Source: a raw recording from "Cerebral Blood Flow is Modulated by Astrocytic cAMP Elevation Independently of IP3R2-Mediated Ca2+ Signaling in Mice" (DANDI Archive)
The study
The authors express bPAC, a bacterial enzyme that makes cAMP under blue light, in mouse cortical astrocytes by AAV. They image astrocyte cAMP, astrocyte calcium or labelled plasma to ask whether raised astrocyte cAMP changes vessel diameter, and whether this needs calcium release through IP3R2.

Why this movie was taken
It is one of several recordings of bPAC mice given a 25 ms blue-light pulse; control mice are the comparison. This is a male C57BL/6j mouse, 11 weeks, under ketamine-xylazine, with somatosensory cortex seen from above by one-photon macroscope. Left: Pink Flamindo fluorescence in astrocytes (brighter as cAMP rises); vessels are dark, single cells not resolved. Right: smoothed change from the first 18 s, mid-grey none, black -4%, white +4%. The clip runs 0 to 119.2 s, 150 frames about 0.8 s apart, each averaging 4 raw frames, and is an excerpt of a longer recording. The pulse is expected at about 19 s but is not stored or clearly visible. Blood volume, movement and bleaching also alter brightness; motion and bleaching are uncorrected. Scale not recorded.

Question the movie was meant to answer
Does astrocyte cAMP indicator brightness change around the time of a brief blue-light pulse, and if so when, where and in which direction?

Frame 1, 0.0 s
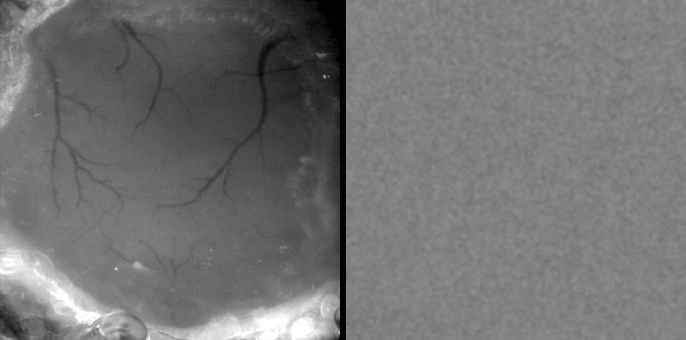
Astrocytes in the superficial somatosensory cortex tile the tissue with fine processes and wrap blood vessels with their endfeet, so they can sense neuromodulators and act on vascular tone. Their cAMP level is a balance: adenylyl cyclases, driven by Gs-coupled receptors such as those for noradrenaline or adenosine, make it, and phosphodiesterases break it down. Here the astrocytes also carry bPAC, which should let a 25 ms blue pulse bypass the receptors and make cAMP directly. Pink Flamindo brightens as it binds cAMP, so the experiment asks whether the pulse raises the astrocyte pool, and in the wider study whether that rise changes vessel diameter.

For now the astrocytes are at rest, about 19 s before the expected pulse. Their pooled indicator signal forms a diffuse glow across the cortex, while branching surface vessels stand out dark, because blood absorbs light and carries no indicator. The change map is nearly uniform, with only fine grain and no patch or vessel pattern, although this frame belongs to its own baseline and should sit close to zero. The absolute cAMP level cannot be read from brightness; xylazine, which suppresses noradrenaline release, probably keeps receptor-driven cAMP low.

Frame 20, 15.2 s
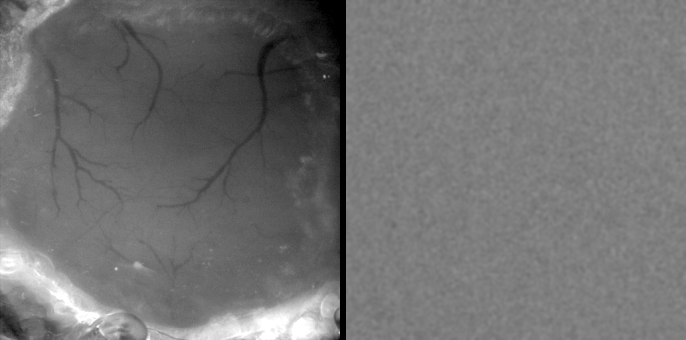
The astrocytes hold a steady baseline through these 15 s, with no sign of a cAMP rise before the expected pulse. The change map stays flat and grainy, without a patch, a travelling front or a border along vessels, so no large group of astrocytes shifts its cAMP together by an amount this indicator can resolve. Synthesis and breakdown are probably close to balanced. The map may be a shade darker from about 10 s, but evenly so and barely beyond the flicker between frames; slow bleaching would explain that as well as a small fall in cAMP.

The surface vessels keep the same course and apparent width, and no vessel outlines appear in the map, which argues against marked dilation or movement of the brain. The quiet also suggests that the imaging light is not driving bPAC progressively, although constant low activity would be hidden in the baseline. A later departure can therefore be judged against a stable start.

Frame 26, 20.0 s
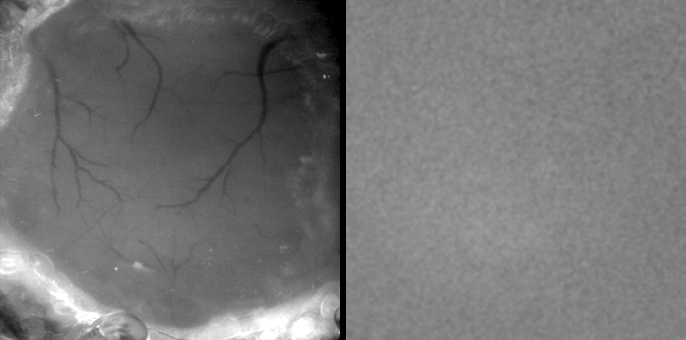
Astrocytes in part of the cortex probably start to accumulate cAMP, about when the pulse is expected. The tissue between the far branches of the two large vessel trees stays level with its surroundings until 18.4 s, then stands out by about 0.25% at 19.2 s and 0.4 to 0.5% at 20.0 s, as a broad, soft-edged brightening. Baseline flicker in this contrast is only about 0.04%, so two successive frames already place the onset between 18.4 and 19.2 s. bPAC switches on quickly once its flavin absorbs blue light, but cAMP must build up molecule by molecule, so a small first step that outlasts a 25 ms flash is plausible.

The brightening does not follow the large vessels, whose apparent widths hold, so dilation or movement explains it poorly. A small fall in blood volume could still mimic it. A direct blue-light effect on the fluorophore is less likely, because blue light caused little increase in cultured cells carrying Pink Flamindo alone (PMC5544736). The map also lifts slightly everywhere by 17.6 s, before the expected pulse; bleaching would not reverse, so the earlier darkening was probably flicker.

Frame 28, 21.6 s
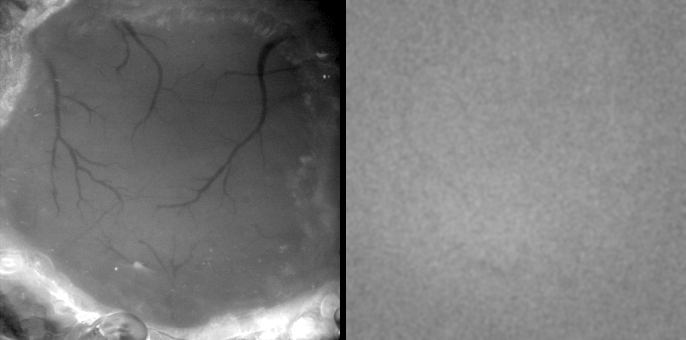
The astrocytes are probably still accumulating cAMP, because the brightening strengthens through 20.8 and 21.6 s rather than falling back. It stays strongest between the far branches of the large vessel trees and the small tree below them, now about 0.9% above the margin outside the cortex, and fades gradually into surrounding cortex, which has risen by about 0.4%. After a 50 ms flash, cAMP-gated currents in bPAC neurons took about 10 s to fall by half (PMC8522238), so cAMP made by bPAC can far outlast a 25 ms pulse, and synthesis for now outpaces phosphodiesterases. The soft gradient fits many astrocytes responding together, with strength probably set by light dose and bPAC or indicator expression. The far side of the cortex reaches half its rise about a second after the centre, but the margin beside it dips at the same time, so this is not good evidence of a spreading signal.

Continued growth weakens flicker and an instantaneous blue-light effect on the fluorophore, though a spreading fall in blood volume remains possible. A thin dark line near the small vessel tree lies over a fixed bright streak there. The streak brightens too, but less than the tissue around it, as expected if it carries little indicator, so dilation need not be invoked.

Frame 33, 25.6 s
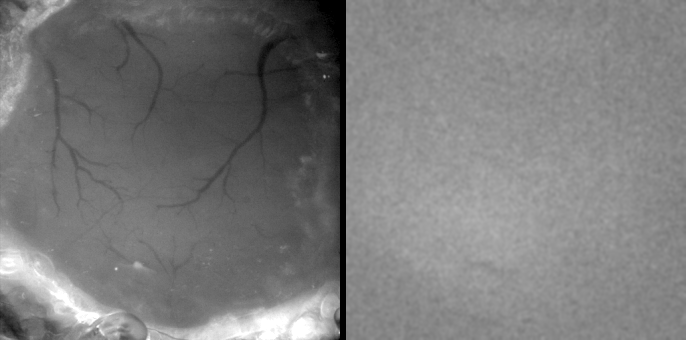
The astrocytes probably hold their raised cAMP over these four seconds rather than adding much more. The brightening keeps its place between the far vessel branches and the small tree, about 0.9 to 1.0% above the margin, and from 22.4 s onward it varies no more than the flicker between frames. Synthesis and breakdown may therefore be nearing a new balance: bPAC probably still makes cAMP, while phosphodiesterases clear more as their substrate rises. Persistence argues further against a flash artefact. The patch does not visibly spread, so there is no sign of a signal passing from astrocyte to astrocyte.

The large vessel tree beside the patch appears in the map as a thin dark trace at 22.4 and 23.2 s, then mostly fades by 24.0 s. The vessel neither moves nor clearly widens, so a brief rise in blood absorbing light there is likelier than displacement or lasting dilation. A second, smaller change starts on the middle vessel, where a short segment has become about 0.1% darker than its surroundings since about 20 s. The line near the small tree keeps pace with the patch, as expected of a bright streak that carries little indicator.

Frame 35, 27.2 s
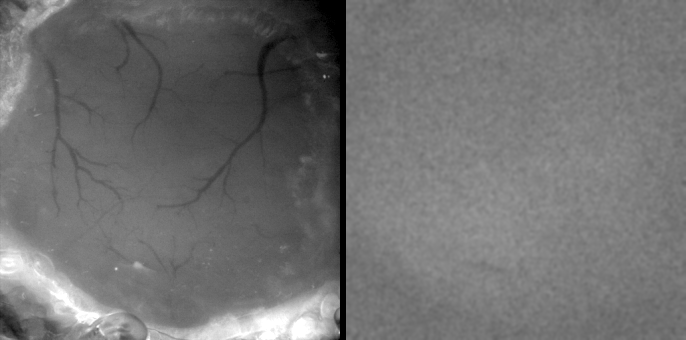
The astrocytes between the far vessel branches and the small tree probably still hold most of their extra cAMP, although the whole map darkens in two steps, at 26.4 and 27.2 s. The margin outside the exposed cortex falls by about 0.6% over the two frames, so most of the dimming is a fluctuation in illumination or detection rather than phosphodiesterases clearing cAMP everywhere at once. A rise in blood volume could dim the cortex, but would not readily explain the margin.

Measured against that margin, the patch falls only from about 0.95 to 0.8%. The shared part of its brightness at 25.6 s was about 0.2%, so nearly all of the earlier rise was local. The small fall in contrast is slightly beyond flicker, and may mark the point where clearance begins to exceed synthesis as bPAC relaxes.

The line near the small vessel tree persists with the patch. The middle vessel's short segment also stays slightly dark, by about 0.14%, which leaves a small local gain in blood or width possible there, although no change in width can be measured.

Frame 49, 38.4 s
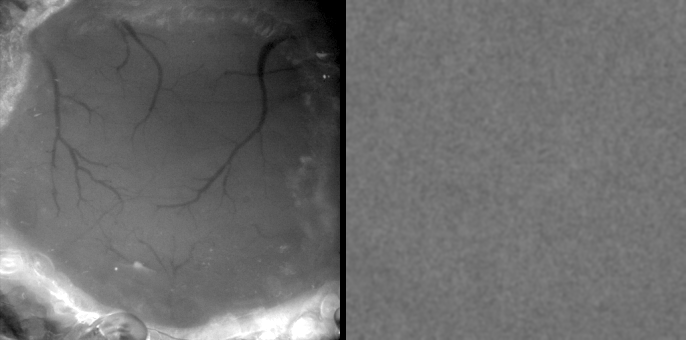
The astrocytes between the far vessel branches and the small tree are probably returning toward their resting cAMP level. Their contrast with the margin is about 0.7% at 28.8 s, half its peak by about 31 s, 0.3% at 34.4 s, 0.24% at 36.8 s and only about 0.1% at 38.4 s, so the decline is gradual and nearly complete. The loss of this local contrast, not just overall brightness, makes a shared illumination fluctuation an insufficient explanation. In frog oocytes, bPAC activity fell with a time constant of about 10 s after light (PMC8522238); as synthesis falls, phosphodiesterases would clear what remains. Any balance suggested at 25.6 s was therefore brief.

A blood-volume transient could follow a similar course, and a late rise in blood volume could mask persisting cAMP. The line near the small tree fades in step with the patch, as expected if the streak there carries little indicator. The middle vessel's dark segment does not fade with it: it deepens to about 0.2%, so its cause is probably separate from the tissue response. By 38.4 s the whole map, margin included, is about 0.4% below baseline; this began with the step at 26.4 to 27.2 s, so illumination suits it better than cAMP falling below rest.

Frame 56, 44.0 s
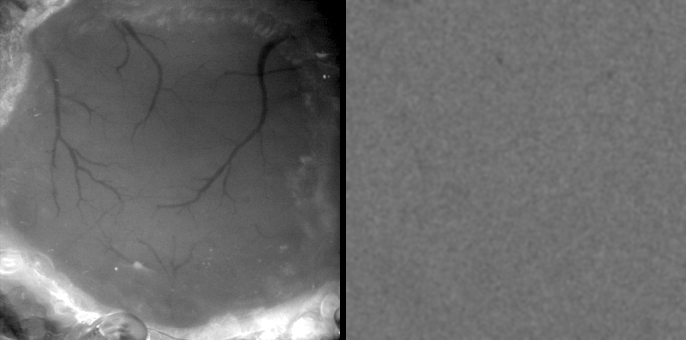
The astrocytes show no renewed cAMP rise over these six seconds, and the last of the local response fades. The cortex between the far vessel branches and the small tree keeps a remainder of about 0.1% above the margin to 42.4 s, too faint to see in a single frame, and none at 44.0 s. Phosphodiesterases have therefore probably caught up with a low rate of synthesis about 25 s after the onset, although a remainder hidden by extra blood volume is still possible. The absence of a second patch or moving front also gives no sign that the brief rise set off a delayed spread among astrocytes.

The whole map lifts slightly from 39.2 to 42.4 s, then darkens at 43.2 and 44.0 s, in the margin as much as in the cortex, so this is shared fluctuation. The middle vessel keeps its short dark segment, about 0.2% below its surroundings on average. Its apparent coming and going is no larger than the grain of the map, so it is better read as a small lasting local change, from slightly more blood or a slight widening, than as brain movement.

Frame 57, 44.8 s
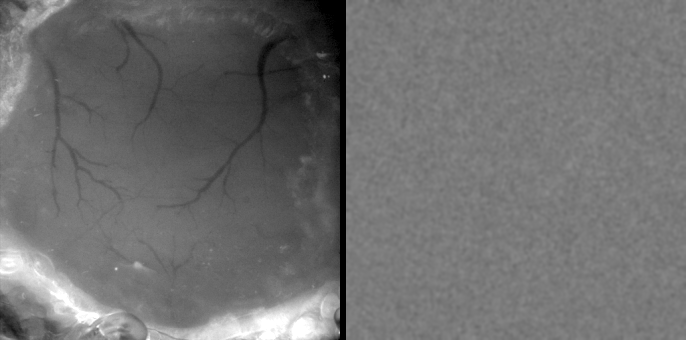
The astrocytes show no new cAMP response in this 0.8 s step. The whole map lightens by about 0.3% from 44.0 to 44.8 s, undoing the last darkening, but the cortex that responded earlier, between the far vessel branches and the small tree, rises no more than its surroundings or the margin. A lift this even and this quick fits shared fluctuation in illumination or detection; a fresh burst of synthesis should favour the area that responded before, where light dose or bPAC expression was probably highest. The astrocytes there have probably stayed near their resting balance, although a remainder below the grain cannot be excluded.

The small dark segment on the middle vessel looks weaker in this frame, but the difference is within the grain, so neither movement nor a change in vascular tone need be inferred from one step.

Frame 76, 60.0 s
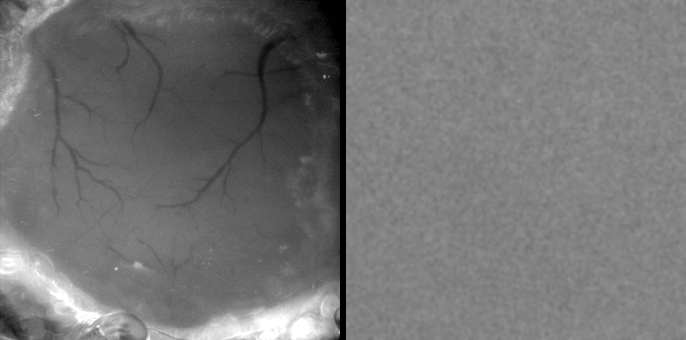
The astrocytes show no second cAMP response over these 15 s, so the brief rise after the expected pulse still stands as the only response in the tissue. The cortex between the far vessel branches and the small tree stays within about 0.1% of its surroundings. This suggests that bPAC activity has largely decayed and that phosphodiesterases keep pace with whatever synthesis remains, though a remainder below the grain is possible.

The whole map dips at 47.2 s, recovers by 49.6 s and is slightly lighter by 57.6 and 60.0 s. The lift includes the margin outside the exposed cortex, so drift in illumination or detection explains it better than cAMP rising in all astrocytes. With brightness back at or just above baseline, there is no visible net bleaching or lasting fall in cAMP, unless the drift hides one.

The middle vessel keeps its small dark segment throughout, near 0.2%, while the cortex as a whole does not measurably move. A slight lasting gain in blood or width at that point fits better than movement, but the change is very small.

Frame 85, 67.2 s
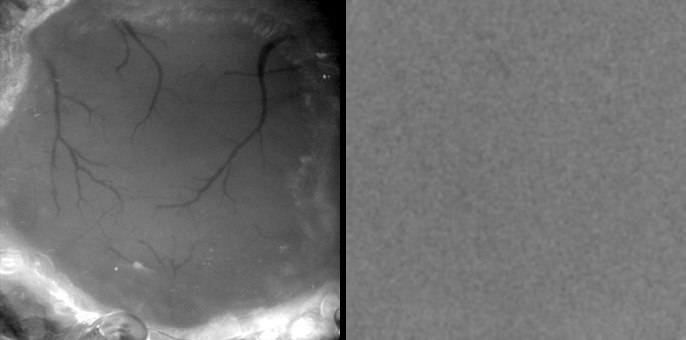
The astrocytes show no new cAMP response over these seven seconds. The cortex that responded earlier stays within about 0.1% of its surroundings, as expected if bPAC synthesis is now low enough for phosphodiesterases to match it, though a remainder below the grain is possible. The whole map, margin included, darkens through 64.0 s, lightens again by 65.6 s and is darkest at 67.2 s. One slightly darker frame does not show cAMP falling below rest.

The middle vessel still carries its short dark segment, about 0.2% below its surroundings; it looks clearer in some frames than others, but only by as much as the grain allows. A thin mark confined to one vessel suggests slightly more blood or a slight widening there. The trunk of the large vessel on the opposite side shows the reverse, a small spot that becomes about 0.25% lighter from about 64 s. Opposite changes on two vessels argue against a common brain movement or a general dilation, and neither is large enough to establish a change in vascular tone.

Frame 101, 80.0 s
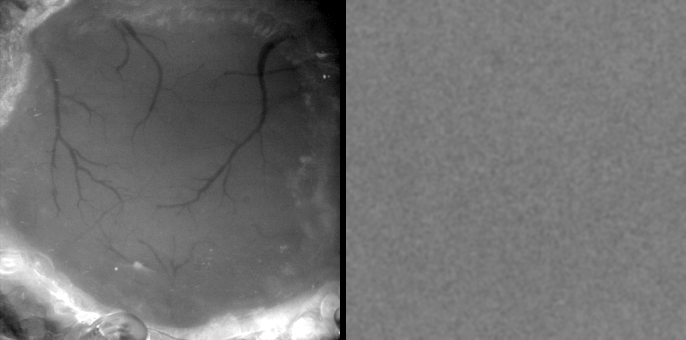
The astrocytes show no new local cAMP rise over these 13 s. The cortex that responded earlier stays about 0.1% darker than its surroundings when averaged over the interval, too little to see in one frame, and the whole map only flickers, lighter at 69.6, 76.0 and 80.0 s and darker at 73.6 and 77.6 s. About a minute after the expected pulse, synthesis and breakdown are probably close to balance again, within what this indicator can resolve; slightly faster bleaching where indicator is densest could explain the small deficit.

The middle vessel's dark segment persists near 0.2%, so a small lasting gain in blood or width remains possible there. At about 71 to 74 s a faint dark trace also follows the large vessel tree beside the responding cortex, with no clear change in its width, and is lost by 75 s; the pale spot on the opposite large trunk lasts to nearly 80 s. These vessels do not change together, which argues against one shared movement. Slow vasomotion, known at roughly 0.1 Hz in brain arteries, or brief blood-volume swings remain possible, but no rhythm is established.

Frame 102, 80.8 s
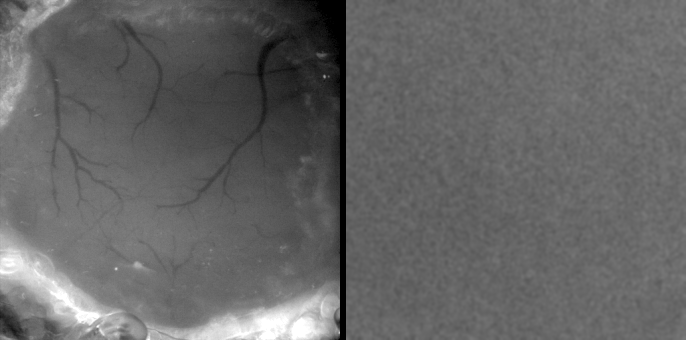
The astrocytes probably did not change their cAMP in this 0.8 s step. The whole map darkens by about 0.6% in one frame, in the margin outside the exposed cortex as well as over the tissue, and margin tissue should not follow cortical astrocytes. Phosphodiesterases clearing cAMP everywhere within one frame would be hard to reconcile with the earlier local response, which took many seconds to fade, so an abrupt change in illumination or detection is the likelier cause.

The darkening is slightly deeper on the side of the left-hand vessel tree and its neighbouring margin than toward the opposite side, as a gentle tilt across the whole field. It is not centred on the cortex that responded earlier, so it gives no support for a local fall in cAMP or a local rise in blood volume. The large vessels keep their apparent widths, so dilation is not evident.

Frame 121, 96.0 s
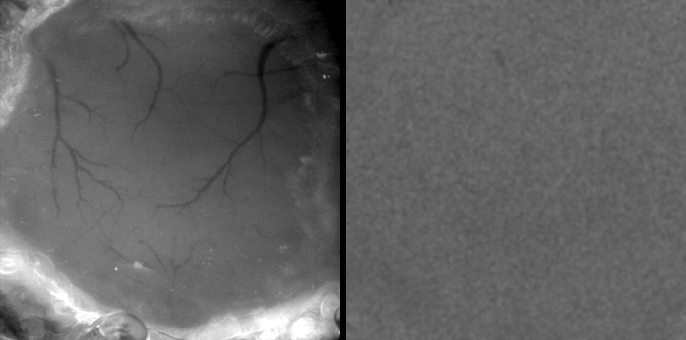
The astrocytes show no renewed local cAMP rise over these 15 s; the cortex that responded earlier does not brighten again. The local response therefore still looks like a single brief event, with phosphodiesterases probably matching whatever synthesis remains. Averaged over the interval, that cortex is about 0.1% darker than its surroundings. Bleaching faster where indicator is densest would explain this as simply as cAMP settling slightly below rest, and slightly more blood would look the same.

The whole map, margin included, stays at the lower level set in the single step at 80.8 s, just under 1% below baseline. A change in illumination or detection that persisted therefore explains most of it; slow bleaching adds little here, and a small cortex-wide fall in cAMP cannot be excluded.

The middle vessel keeps its dark segment near 0.2%. It looks strongest at 96.0 s, but one frame is within the reach of the grain. With no steady light partner, a slight gain in blood or width at that point fits better than displacement.

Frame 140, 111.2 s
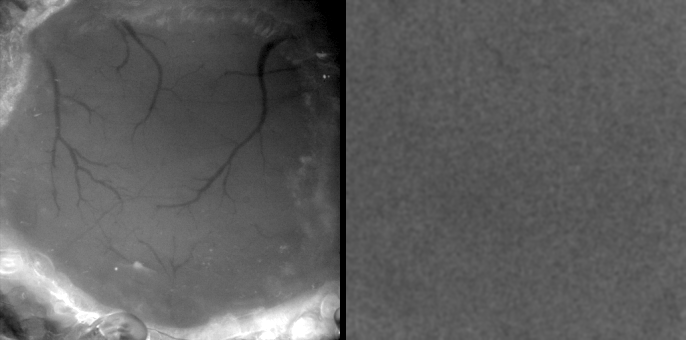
The astrocytes show no second cAMP rise over these 15 s, about 90 s after the expected pulse. The whole map stays below baseline, with small flicker, and is near its darkest at 111.2 s, at roughly 1%. Because the margin darkens too, the illumination step at 80.8 s and a slow drift since then account for most of this, and a genuine cortex-wide fall in cAMP cannot be separated from it.

The cortex that responded earlier stays slightly darker than its surroundings throughout, by about 0.14%; single frames such as 111.2 s show it barely above the grain. Bleaching is the simplest cause, since tissue holding more indicator loses more light, and extra blood absorbing light could add to it. Phosphodiesterases holding cAMP just below rest is possible, but nothing here singles it out.

The middle vessel's dark segment remains near 0.2%, seen at 111.2 s as a thin curved line; its differences between frames are no larger than the grain. It is a small lasting local change, perhaps slightly more blood or a widening of a few per cent at most.

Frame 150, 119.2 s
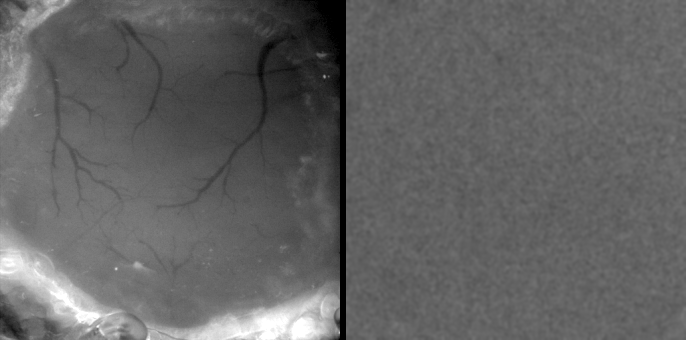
The astrocytes end the clip without a second cAMP rise, about 100 s after the expected pulse. The cortex that responded earlier remains about 0.1% darker than its surroundings to the end, too little to see in one frame. Uneven bleaching or blood would explain it, so it does not show phosphodiesterases overshooting below rest. The whole map, margin included, flickers but stays close to 1% below baseline, most of it set by the abrupt step at 80.8 s, which suits illumination better than a cortex-wide fall in cAMP.

The middle vessel's dark segment is still present at about 0.2%, with frame-to-frame differences within the grain. A slight lasting gain in blood or width at that point is possible, but general dilation is not evident.

Overall, one local brightening of about 1% began at about 19 s, held to about 26 s, fell to half by about 31 s and was gone by about 44 s. A brief burst of bPAC synthesis followed by clearance is the likeliest explanation, but blood volume could contribute, and only control mice carrying the same cAMP indicator can show whether bPAC was needed.

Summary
Cortical astrocytes set their cAMP by balancing cyclase synthesis against phosphodiesterase breakdown; here bPAC should add a light-driven source that bypasses receptors. The astrocytes held a steady baseline until 18.4 s. Pink Flamindo then brightened in a broad, soft patch between the far branches of the large vessel trees and the small tree: present at 19.2 s, about 0.9% above the margin outside the cortex at 21.6 s, and held at 0.9 to 1.0% to 25.6 s. Surrounding cortex rose less. A shared dimming at 26.4 to 27.2 s cut across it, but the patch kept about 0.8% of contrast, fell to half its peak by about 31 s, to about 0.1% by 38 s and to nothing by 44 s. This probably reflects synthesis outlasting the pulse, then phosphodiesterases clearing cAMP as bPAC relaxed, whose activity falls with a time constant near 10 s in oocytes (PMC8522238). No second local rise appeared by 119.2 s. At 80.8 s the whole map, margin included, dropped about 0.6% in one frame and stayed low, so illumination or detection is the likely cause. The large vessels showed no general change in width.

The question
Yes for brightness, only partly for cause. Indicator brightness rises at 19.2 s, close to the expected pulse, in one broad cortical area rather than along vessels. The 20.0, 21.6 and 25.6 s frames show the rise, and 28.8 to 38.4 s show its loss. The contrast with the margin, about 1%, is the best measure, since only about 0.2% of the 25.6 s brightness was shared. Another recording of this mouse and three of other bPAC mice rise at the same time, in a similar broad region, and peak at roughly 24 to 26 s, which ties the event to the protocol. A control mouse shows no comparable rise, but it carries a calcium indicator, so it does not test the cAMP signal. The direction fits higher astrocyte cAMP; a fall in blood volume could still contribute, and the pulse itself is not recorded. Later brightness changes, shared with the margin, do not establish a cAMP change.

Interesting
First, the astrocyte response is regional and brief, about 12 s from onset to half-decay and 20 to 25 s in all. Uneven light dose or expression could set its shape, with bPAC relaxation and phosphodiesterases setting the decay. The far side of the cortex reaches half its rise about a second late, but the margin there dips at the same moment and the other recording of this mouse does not repeat it, so spread is not shown. I am confident in the patch, moderately in its cause. Mapping expression and light, then repeating with a phosphodiesterase inhibitor, would separate these.

Second, the thin dark line near the small vessel tree follows the patch closely in time and lies over a fixed bright streak. The streak brightens less than the tissue around it, probably because it carries little indicator, so the line is weak evidence for dilation. The same line recurs in the other recording of this mouse. Imaging labelled plasma there would test this.

Third, a short segment of the middle vessel darkens by about 0.1% from about 20 s, reaches 0.2% by about 36 s and stays so to the end; its apparent blinking is grain. Slightly more blood, or a local widening of a few per cent at most, could cause it. The onset near the pulse may be coincidence, since the other recording of this mouse does not show it. Faster imaging of diameter in bPAC and control mice would distinguish these.

